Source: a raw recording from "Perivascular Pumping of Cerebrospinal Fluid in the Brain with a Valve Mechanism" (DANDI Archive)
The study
The authors use two-photon microscopy in living mice to image penetrating branches of the middle cerebral artery at two depths (0 and 100 µm), with whisker air puffs as the stimulus. They ask how arterial wall motion could move cerebrospinal fluid along the spaces around these vessels.

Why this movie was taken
It is one of many recordings made to follow vessel width before, during and after whisker stimulation; it was not picked for what it shows and may be uneventful. The mouse is a living male C57BL/6JRj, 104 days old, imaged at 0 µm, the upper plane. There is one grayscale panel. FITC dye in the blood makes vessel lumens bright, so lumen width reports diameter; the vessel wall and the surrounding fluid are not labelled. The round profile near the centre is the penetrating artery in cross-section; the other vessels are not identified. Timing by protocol: baseline 0 to 30 s, air puffs 30 to 60 s, no stimulus 60 to 91 s. Each of the 180 frames averages 30 raw frames (about 0.5 s), so heartbeat pulsation is not resolved. Contrast is fixed, the picture is enlarged 3x, and motion and bleaching are uncorrected. Comb-like edges are a scan artefact. The scale is not recorded, and the picture may be rotated or mirrored.

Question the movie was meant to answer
Does the width of the penetrating artery change over the recording, and if so, when and how does this relate to the air puffs?

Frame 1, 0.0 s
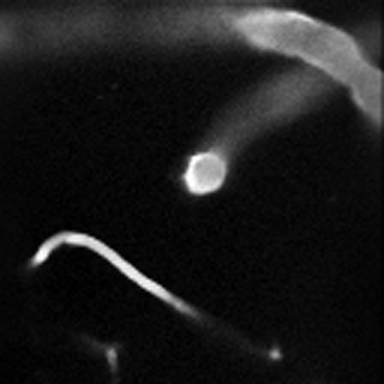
The penetrating artery carries blood from the pial surface down into the cortex, and here it is cut across at the upper plane, so its dye-filled lumen appears as a compact, nearly round profile. A blurred, out-of-focus limb runs from it toward the wide vessel nearby and is probably its surface feed, bending to dive; whether the two actually join cannot be seen, and the wide vessel could be a pial artery or a vein. The thin, looping vessel is capillary-sized. The artery's bright rim and duller core fit plasma carrying the FITC near the wall while red cells, which exclude dye, crowd the centre. The rim is thickest opposite the limb, so a tilted or sloping wall may contribute.

In arteries like this, unlabelled smooth muscle sets the width. Its tone drifts in slow vasomotion, and in other work neural activity relaxes it, starting to widen the lumen within about a second [PMC11369082]. Whisker puffs should recruit that response if this artery supplies the activated barrel cortex. A moving wall would also displace fluid in the space around it, which is dark here and can only be inferred.

The artery is now at the start of baseline, open and perfused, roughly one-ninth of the field across. One frame cannot show whether its muscle is relaxed, constricted or mid-oscillation; this width is the reference for what follows.

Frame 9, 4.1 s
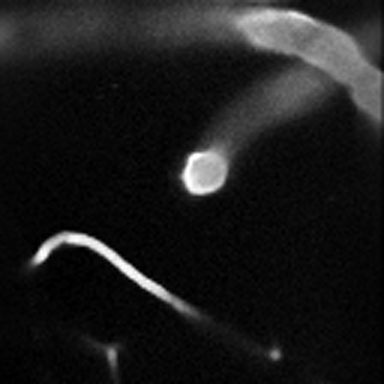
The penetrating artery is dilating well before any air puff. Its lumen holds nearly steady for the first second or so, then widens steadily to about 6% above the starting width. Opposite walls move apart, so this is expansion rather than sideways drift, and the nearby capillary keeps its width and course, which argues against a general focus or brightness change. A small axial shift is not fully excluded.

The likely cause is a partial loss of smooth muscle tone, letting blood pressure push the wall out. It could be the rising phase of vasomotion, or the result of spontaneous whisking or a change in arousal, neither recorded here. In two other recordings of this mouse the artery also widens in the first few seconds and peaks 4 to 5 s after the start, so the animal may be reacting to the scan beginning; that is a guess. The feeding limb is too blurred to show a change of this size, and the wide vessel shows none.

Baseline is therefore moving, so a puff response must be judged against this drift, not the first frame alone.

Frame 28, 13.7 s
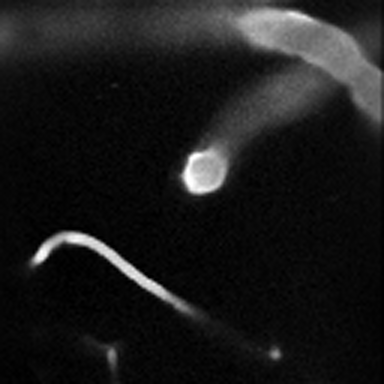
The penetrating artery has stopped dilating, held its new width for about eight seconds, and is just starting to regain tone. Its lumen stays within 1% of the 4.1 s width until about 12 s, so wall tension and blood pressure appear to have balanced with the smooth muscle partly relaxed; by 13.7 s it is 1 to 2% narrower, a small change but larger than frame-to-frame flicker.

This weakens the earlier reading of a regular vasomotion phase. In other work, vasomotion in mouse cortical arteries often cycles at around 0.1 Hz [PMC11369082], so a cycle of that kind should have narrowed the vessel clearly within these ten seconds. A slower oscillation or an arousal-linked dilation that is now fading would fit better, but neither can be tested here.

The feeding limb blends slightly more into the artery's edge, probably through a small focus shift. The capillary keeps its course and nearly its width, and its slight dimming may be bleaching or a small focus change. With the wall nearly still for most of this time, there is little slow motion to displace the surrounding fluid.

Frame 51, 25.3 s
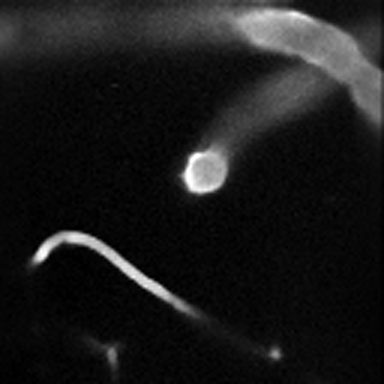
The penetrating artery has slowly regained much of the tone it lost at the start. Its lumen narrows until about 22 s, to some 3% below the early plateau and within 2 to 3% of its first width, then fluctuates by about 1% up to 25.3 s. Each step is near frame-to-frame flicker, but the trend over ten seconds exceeds it. Most of the retreat is in the wall away from the feeding limb, while the edge nearest the limb hardly moves, so a small tilt could contribute. The blurred feeding limb shows no matching change large enough to measure. The capillary and the wide vessel keep their course, with no clear change in width.

Smooth muscle has probably contracted again as whatever relaxed it wore off. A rise over three seconds and a decay over about ten looks more like a single dilation than a strong 0.1 Hz vasomotion cycle. The artery is now in a partly contracted state, leaving room to dilate. The puffs, about five seconds away, will therefore act on a nearly steady artery.

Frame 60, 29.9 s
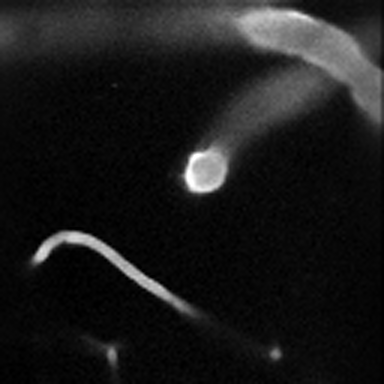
The penetrating artery reaches the end of baseline with its tone nearly unchanged, while its blurred feeding limb appears to widen upstream. The artery's lumen stays within about 1% of its width at 25.3 s and only 2% above its first width, so the early dilation has largely been reversed. The limb behaves differently: from about 27 s it broadens by roughly 7 to 10%, almost entirely along one edge. Surface smooth muscle may be relaxing before the diving segment does, but the limb lies out of focus, and a shift or focus change would look much the same. By protocol the puffs have not yet begun, so they should not be the cause.

Inside the capillary, the dye signal dims along its middle stretch at 26.4 s, recovers by the next frame and dims again at 29.9 s, without a clear change in width. Red cells exclude the plasma dye, so these passing dips probably reflect denser red-cell traffic; bleaching would not recover so quickly.

Puffs begin at about 30 s, so this steady width is the best reference for any evoked response.

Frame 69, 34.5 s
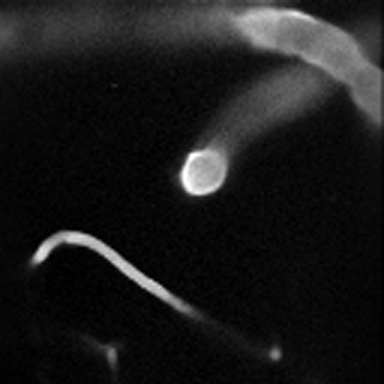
The penetrating artery is dilating a few seconds into the air-puff period. Its lumen stays near baseline width until about 32.4 s, then widens, fastest after 33.4 s. By now it is about 8% wider than at 29.9 s, and both the long and short axes have grown. Most of the movement is in the wall on the side away from the feeding limb, while the opposite edge barely moves, so the lumen expands rather than only shifting. The neighbouring capillary shows no comparable change in width or course, which argues against a general focus change.

The timing fits neurovascular coupling: in other work, whisker stimulation lowers smooth muscle calcium just before the artery dilates, with onset in about a second [PMC11369082], so pressure pushes the relaxed wall outward. The delay here is longer, but puff timing is known only from the protocol. Two other recordings of this mouse dilate at almost the same moment, which strengthens the evoked reading, although the slightly smaller dilation at 4.1 s shows the artery also widens without puffs. The feeding limb is broadest from about 30 to 33 s and no longer growing as the artery opens; blur prevents a firm reading, and the wide vessel shows no clear change.

The lopsided expansion may mean the artery is tethered on one side or tilted. The advancing wall probably pushes on the surrounding fluid, though no fluid movement is visible.

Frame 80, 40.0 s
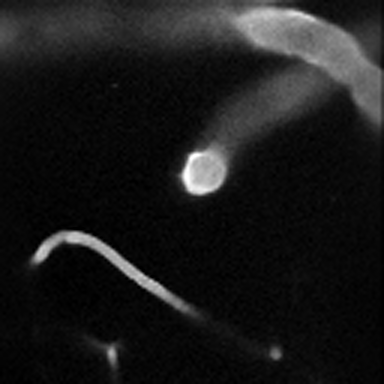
The penetrating artery has passed its peak and is starting to regain tone while the puffs continue. Its lumen stays at the dilated width, widest around 35 s, then eases inward mainly after 38 s. By 40.0 s it is about 4% narrower than at the peak and has given back about half of the dilation, remaining about 4% wider than before the puffs. The wall facing away from the feeding limb makes most of the retreat while the opposite edge barely moves, so this is constriction rather than only a shift. The capillary keeps its course without a matching change in width.

A peak about five seconds after puff onset followed by partial recovery fits an evoked response that fades as the neurons adapt, or as smooth muscle calcium rises again. A spontaneous fluctuation that happened to overlap the puffs would look similar. The feeding limb has slimmed back toward its width before the late-baseline swelling, which may mean shared constriction, but its blur prevents a firm measurement. The outline looks more angular, perhaps because the wall recoils unevenly. The receding wall should leave more room for surrounding fluid, which remains unseen.

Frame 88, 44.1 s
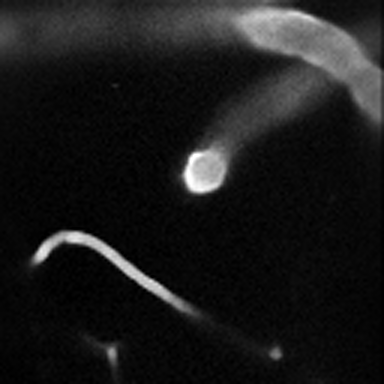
The penetrating artery is slowly regaining tone while the puffs continue. Its lumen narrows another 2 to 4% over these four seconds, bringing it close to its width just before the puffs. The wall away from the feeding limb creeps inward while the opposite edge barely moves, mirroring the lopsided dilation; tethering or tilt could still explain this. The retreat is slower than the opening, and each step is near flicker size, so only the overall trend is convincing.

Smooth muscle is probably contracting again as the vasodilator drive fades, perhaps through neural adaptation. Near-recovery under continued stimulation fits a transient evoked response, but a spontaneous fluctuation remains possible. The slow inward movement should make room for surrounding fluid, which is still unseen.

The capillary's plasma signal brightens along its length at 44.1 s without a clear width change, and the artery does not brighten with it. Fewer red cells in that stretch is a likely cause, though one frame cannot establish a flow change.

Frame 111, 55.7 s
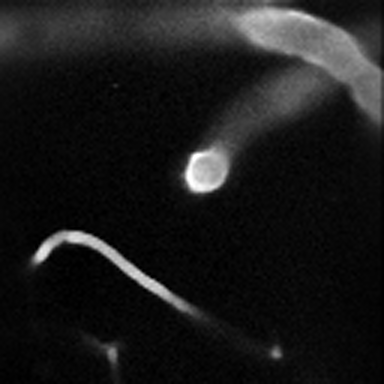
The penetrating artery finishes constricting and then holds a nearly steady tone through this later part of the air-puff period. Its lumen narrows a further 2% by about 48 s, slightly below its width just before the puffs and back to its first width of the recording, and is still about 1 to 2% narrower at 55.7 s than at 44.1 s. The profile also drifts a little toward the feeding-limb side, with both edges moving the same way, so that part is displacement. Smooth muscle has probably regained all the tone it lost earlier.

No second dilation comparable to the one peaking near 35 s appears, although the puffs continue. This fits an early response followed by adaptation, with a slight undershoot, but a chance early fluctuation remains possible. The nearly still wall would drive little slow displacement of the unseen surrounding fluid.

The capillary's plasma signal dims by 46.1 s and later partly recovers without an obvious width change, so the brightening at 44.1 s was probably passing red-cell variation. In the small branching vessel, plasma disappears from part of one limb for about 1.5 s around 50.2 to 51.2 s while its neighbouring arm stays lit, as if red cells or a white cell briefly filled it.

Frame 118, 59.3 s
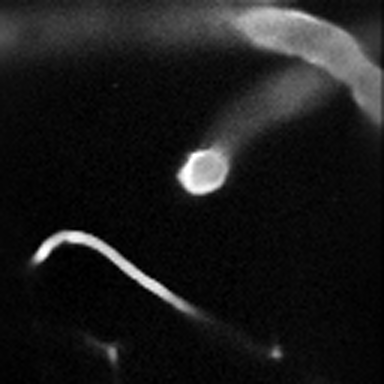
The penetrating artery dilates again, just before the puffs are due to end. Its lumen changes little until 56.8 s, pushes outward by 57.8 s, then holds through 59.3 s. It is roughly 12 to 16% wider along the axis of greatest movement but only a few percent across it. The wall away from the feeding limb advances into a blunt point while the opposite edge stays put; the capillary keeps its place and width, arguing against whole-field motion.

Smooth muscle has probably relaxed again, with the lopsidedness reflecting tilt or tethering. The point grows where a faint haze already lay, so a side-branch mouth or sloping segment entering the plane could exaggerate the widening.

The 55.7 s reading of one early response followed by adaptation now looks too simple. Renewed evoked drive, an arousal shift or slow spontaneous fluctuation could explain this dilation, but puff offset cannot, because it starts earlier. The advancing wall probably displaces fluid mainly on that side, though the fluid is unseen.

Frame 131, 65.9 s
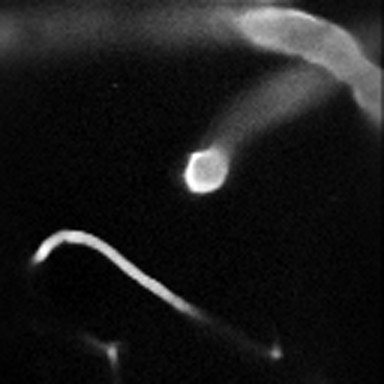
The penetrating artery is regaining tone in the seconds after the puffs stop. Its lumen nearly holds its dilated shape through 60.3 s, then narrows gradually, ending about 11% slimmer along the axis of greatest movement but only a few percent across it. The wall away from the feeding limb retreats and its blunt point flattens, while the opposite edge barely moves. This nearly reverses the dilation seen at 57.8 s, which again suggests tethering, tilt or a sloping segment leaving the plane.

Smooth muscle is probably contracting as vasodilator drive fades. The timing fits puff offset, but a spontaneous dilation ending by chance would look similar, and the artery also constricted earlier while puffs continued. The feeding limb shows no clear matching constriction. The receding wall should make room for surrounding fluid, which is unseen.

The capillary dims in patches at 60.3 s and largely recovers by 61.3 s without changing width, consistent with passing red cells.

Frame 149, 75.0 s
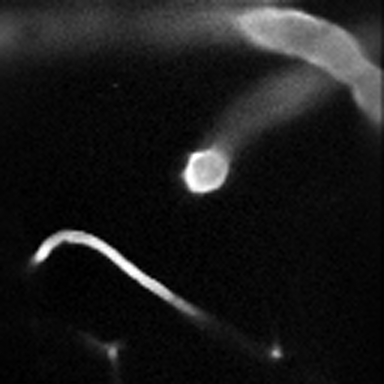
The penetrating artery has largely settled after the puffs, with its smooth muscle holding a nearly steady tone. Its lumen keeps almost the same width from 65.9 s through the early 70s, and by 75.0 s it is at most 3 to 5% wider along the axis that moved before, with no clear change across it. The wall away from the feeding limb again edges out slightly into a corner, but this is close to flicker size and could be a small tilt or focus change rather than relaxation.

The constriction that followed the puffs has therefore stopped, probably because muscle tone and blood pressure are back in balance. A stable width without stimulation is compatible with loss of evoked drive, but the quiet stretch during the puffs shows that stability alone cannot identify the cause. The nearly still wall would drive little slow displacement of the unseen fluid.

The capillary's plasma signal brightens along its middle stretch and dims at its bend at 75.0 s without changing width, probably reflecting uneven red-cell spacing.

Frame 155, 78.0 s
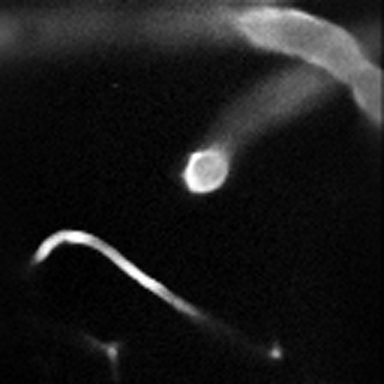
The penetrating artery keeps its tone steady about eighteen seconds after the puffs stopped. Its lumen stays within about 1 to 2% of its 75.0 s width, below flicker, and opposite walls hold their places. The slight corner on the side away from the feeding limb persists without growing, so the small widening suggested at 75.0 s has not become another dilation. Smooth muscle tension and blood pressure are probably balanced, leaving little slow wall motion to displace the unseen surrounding fluid. The feeding limb and wide vessel show no clear change either.

The capillary remains perfused at constant width while its plasma signal redistributes. The bend brightens by 75.5 s, and by 78.0 s dimmer stretches lie just beyond the bend and farther along the vessel. This supports uneven red-cell spacing over bleaching, which would not brighten any stretch. Each frame averages about half a second, probably blending many passing cells, so neither flow direction nor speed can be read from these patches.

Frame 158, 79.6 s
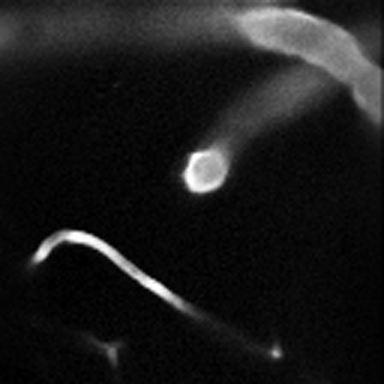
The penetrating artery holds its tone nearly twenty seconds after the puffs. Its lumen stays within about 1 to 2% of its 78.0 s width, no more than flicker, and the small corner away from the feeding limb neither grows nor retreats. Smooth muscle force and blood pressure probably remain balanced, so slow wall motion adds little drive to the unseen surrounding fluid.

The capillary is where contents change: its plasma signal evens out at 78.6 s, dims just past the bend at 79.1 s, and by 79.6 s is dim before the bend and along the middle stretch, with brighter plasma between. Its width and course hold, so this is unlikely to be constriction. Uneven red-cell traffic is the likely cause: each frame pools only 30 snapshots, so chance differences in where cells were caught could leave such patches. They do not advance consistently one way, so they show neither flow direction nor a delayed response to the puffs.

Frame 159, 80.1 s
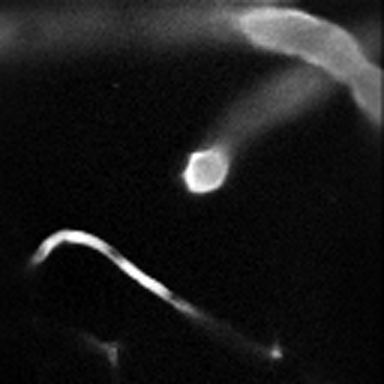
The penetrating artery holds its tone unchanged twenty seconds after the puffs. Its lumen and the small corner away from the feeding limb match those at 79.6 s, so this half second shows no sign of a delayed response.

The capillary again redistributes its contents at constant width. Plasma signal refills the stretch just before the bend and brightens the middle, while a distinct dim gap forms on the descending limb beyond the bend and another appears farther along. The near end also dims.

Earlier I suggested that chance snapshots of passing red cells could leave such patches. The fairly sharp edges of these gaps make that less convincing, because fast, steady traffic should blur out over half a second of averaging. Red cells may instead be moving slowly or pausing briefly in small clusters with plasma between them. The gaps cannot be matched securely between frames, so flow direction and speed remain unknown.

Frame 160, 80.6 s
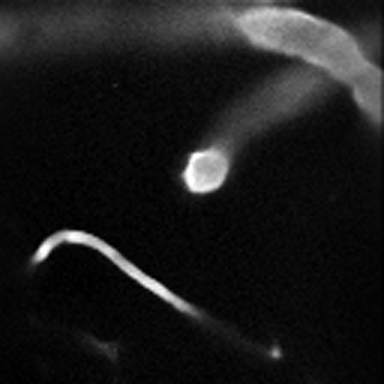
The capillary's red-cell traffic evens out within half a second, while the penetrating artery holds its tone. The two dim gaps seen at 80.1 s, on the descending limb and farther along, are gone. Plasma signal there is now a smooth intermediate level, and the bright plasma stretches between them have dimmed while the near end has brightened. Width and course do not change, so cells and plasma have redistributed without the capillary constricting.

This fits the idea of a brief slowing or pause: clusters that sat still long enough to leave sharp gaps have moved on, and steadier flow now blends cells and plasma over the averaging time. At the same moment, one limb of the small branching vessel loses most of its plasma signal while its neighbouring arm and the capillary's far end stay lit, so a red-cell cluster or white cell has probably entered it; a focus change should have dimmed more than that limb. Flow direction and speed remain unreadable.

The artery's lumen matches 80.1 s within flicker, so the capillary's change needs no change in arterial width, and there is still no delayed response to the puffs.

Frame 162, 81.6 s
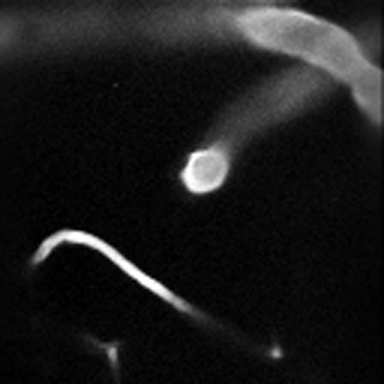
The capillary fills with plasma along most of its length over this second, and the limb of the branching vessel that emptied at 80.6 s lights up again. In the capillary, a dim patch at the bend at 81.1 s is gone by 81.6 s, leaving the bend and middle stretch evenly bright, while the near end dims. Width barely changes, so fewer red cells, rather than dilation, probably explain the brightening. In the branching vessel the limb regains its usual brightness by 81.1 s and keeps it, as expected if the cells that blocked out the dye have moved on.

An axial tissue shift explains this less well: the branching vessel's other arm stays level throughout, and the capillary's far end fades only at 81.1 s and is back to normal by 81.6 s.

The penetrating artery's wall away from the feeding limb edges outward while the opposite edge stays put, widening the lumen about 3% on that axis and 1 to 2% overall. This could be early smooth muscle relaxation, though it is only slightly above flicker, and a small tilt could bring the sloping corner into view.

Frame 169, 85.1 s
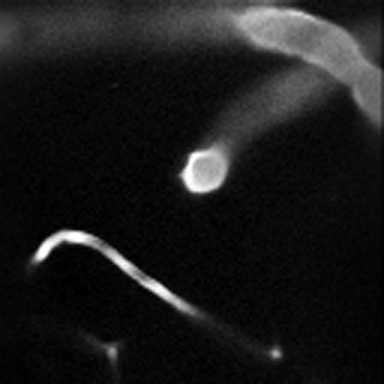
The penetrating artery keeps the small widening that began at 81.6 s, about 25 seconds after the puffs. Its lumen stays within about 1% of its 81.6 s width, roughly 2% above the steady level of the late 70s, so that outward step was not a one-frame flicker. Slight smooth muscle relaxation is the likeliest reading, with a small axial shift the main alternative; the slow motion should displace little of the unseen fluid.

The capillary's red-cell traffic alternates between mixed and clustered at constant width. Plasma signal evens out by 82.6 s, a gap opens beyond the bend at 83.1 s and is gone by 84.1 s, then two gaps stand out at 85.1 s. The 83.1 s gap lies near one seen at 80.1 s, but the two at 85.1 s lie elsewhere along the limb, so there is no single fixed point where cells are held up. Irregular cell supply, or brief slowing anywhere along the limb, fits better; direction and speed remain unreadable.

The branching vessel's limb dims again for one frame at 83.1 s and recovers. The capillary's far end fades in that same frame, so passing cells and a brief focus shift are both possible for this dip.

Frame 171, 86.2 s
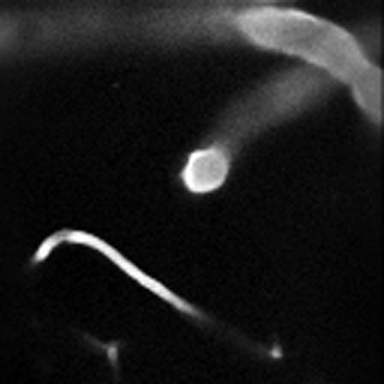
The capillary clears red cells from its descending limb within about a second, while the penetrating artery keeps its tone. The two gaps seen at 85.1 s blend into mixed, intermediate signal by 85.7 s. By 86.2 s, plasma dye fills the limb and middle stretch almost evenly, leaving one dim patch at the top of the bend. Width barely changes, and neither the branching vessel nor the capillary's far end changes much, so fewer red cells explain this better than dilation or a focus shift.

A similar sequence ran from 80.1 to 81.6 s: gaps, mixing, then bright plasma with a brief dim patch at the bend. Red cells may be held up at the curve while plasma slips past, emptying the stretch beyond. That would require flow from the bend into the limb, which these frames cannot confirm; irregular cell supply would look similar.

The artery's lumen stays within about 1 to 3% of its 85.1 s width, so the capillary's change needs no arterial response, and no delayed effect of the puffs appears.

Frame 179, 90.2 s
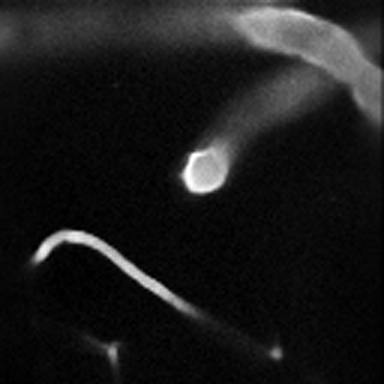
The capillary returns to steady, mixed red-cell traffic, while the penetrating artery continues a slow, slight dilation. The dim patch at the bend clears by 86.7 s, and the bright plasma in the descending limb fades to an even, intermediate level by about 87.7 s. It then stays smooth through 90.2 s without a clear change in width, so red cells have probably refilled the limb and now pass regularly enough to blur together. No new gaps appear, so the hold-up at the bend that I suggested was at most intermittent, and irregular cell supply explains it equally well.

The artery's lumen gains another 1 to 2% over its 86.2 s width. The step is small, but since 80.6 s the widening adds up to 3 to 4%, several times the flicker, and now shows on both axes, so smooth muscle has probably relaxed a little. Its junction with the feeding limb also looks fuller, which could be part of this or a small focus shift. Starting twenty seconds after the last puff, it is more likely a spontaneous drift in tone than a late response. The two larger dilations both fell within the puff period, which fits an evoked response, but the baseline dilation means one trial cannot establish the cause.

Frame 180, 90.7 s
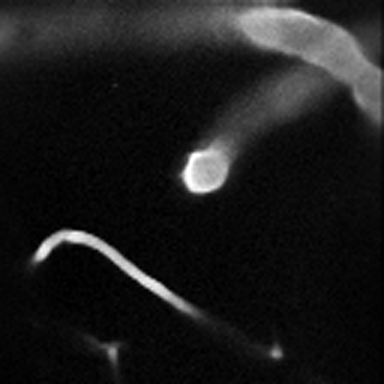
The penetrating artery ends the recording slightly relaxed. Its lumen matches its 90.2 s width within flicker, keeping the 3 to 4% it gained over the last ten seconds and ending about 5% wider than in the first frame. So gradual a movement would add little slow drive to the unseen surrounding fluid.

The capillary's plasma signal brightens slightly along the lower descending limb at constant width, with no gaps. The step is close to flicker and fits ordinary variation in well-mixed red-cell traffic.

Over the whole recording, the artery widened modestly in early baseline and had lost much of that by 22 s, dilated twice during the puffs (peaking near 35 s and again around 58 to 60 s), narrowed after each to about its first width, stayed nearly still from about 66 to 80 s, and then widened slowly to the end. The first puff-period dilation has the timing expected of neurovascular coupling and recurs at nearly the same time in two other recordings of this mouse. The baseline dilation, the quiet stretch under continued puffs, the late drift and the one-sided second dilation, which tilt or axial shift could exaggerate, leave spontaneous fluctuation as a live alternative for the rest; averaged trials would be needed to separate them.

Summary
The penetrating artery carries blood from the brain surface into the cortex, and its unlabelled smooth muscle sets lumen width against blood pressure. The artery widened about 6% by 4.1 s without stimulation, held to about 12 s, and by 22 s had lost over half of that gain. It dilated from about 32.5 s to 8 to 9% above its pre-puff width, peaking near 35 s, and by 48 s had regained its starting tone although puffs continued. A second, lopsided dilation began at about 57 s, before puff offset, reached about 12% on one axis but 7% overall, and reversed by 65.9 s. The artery was nearly still until about 80 s, then widened slowly by 3 to 4% to the end. Its blurred feeding limb also broadened by about 10% from 27 s, before the puffs, though focus could explain that. A nearby capillary kept nearly its width while its plasma signal shifted between even and patchy, probably through uneven red-cell traffic. Wall motion probably displaced surrounding fluid, but that fluid is unlabelled.

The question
Yes, the artery's width changes, but the movie only partly answers how this relates to the puffs. The clearest change is dilation between 32.4 and 35 s, a few seconds after puff onset, with narrowing by 44.1 s. In two other recordings of this mouse the artery dilates at almost the same moment, which makes an evoked response likely. A second dilation runs from about 57 to 60 s; it is mostly one-sided, so tilt or focus may exaggerate it, and its timing is less consistent between recordings. The artery also widened by 4.1 s and again after 80 s without puffs, and the start-of-recording dilation recurs in the same two recordings, so it may be a reaction to scanning. In recordings of other mice, similar dilations also appear outside the puffs. Averaged repeats and no-puff controls could separate evoked from spontaneous dilation.

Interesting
1. The capillary's plasma signal is patchy from about 74 to 87 s, with sharp gaps at 80.1, 83.1 and 85.1 s, and even for most of the rest. Red cells may slow in clusters then. The artery was just as narrow around 48 to 56 s without such patches, so arterial width alone does not explain it. Confidence is moderate for uneven traffic, low for pauses. Fast line scans would test this.

2. One limb of the small branching vessel loses its plasma signal for about 1.5 s near 50.2 to 51.2 s and for one frame at 80.6 s, while its neighbouring arm and the capillary's far end stay bright. A red-cell cluster or white cell is more plausible than an axial shift. Confidence is moderate that it is local, low for which cell; white-cell labelling would help.

3. The two puff-period dilations differ in shape. Near 35 s the whole lumen grows and the bright crescent opposite the feeding limb keeps its thickness; near 58 s the crescent itself thickens by about a quarter and draws out to a point. The second may partly be a sloping wall or side-branch mouth entering the plane. Confidence is moderate for the difference, low for the cause. Wall imaging at several depths would separate these.

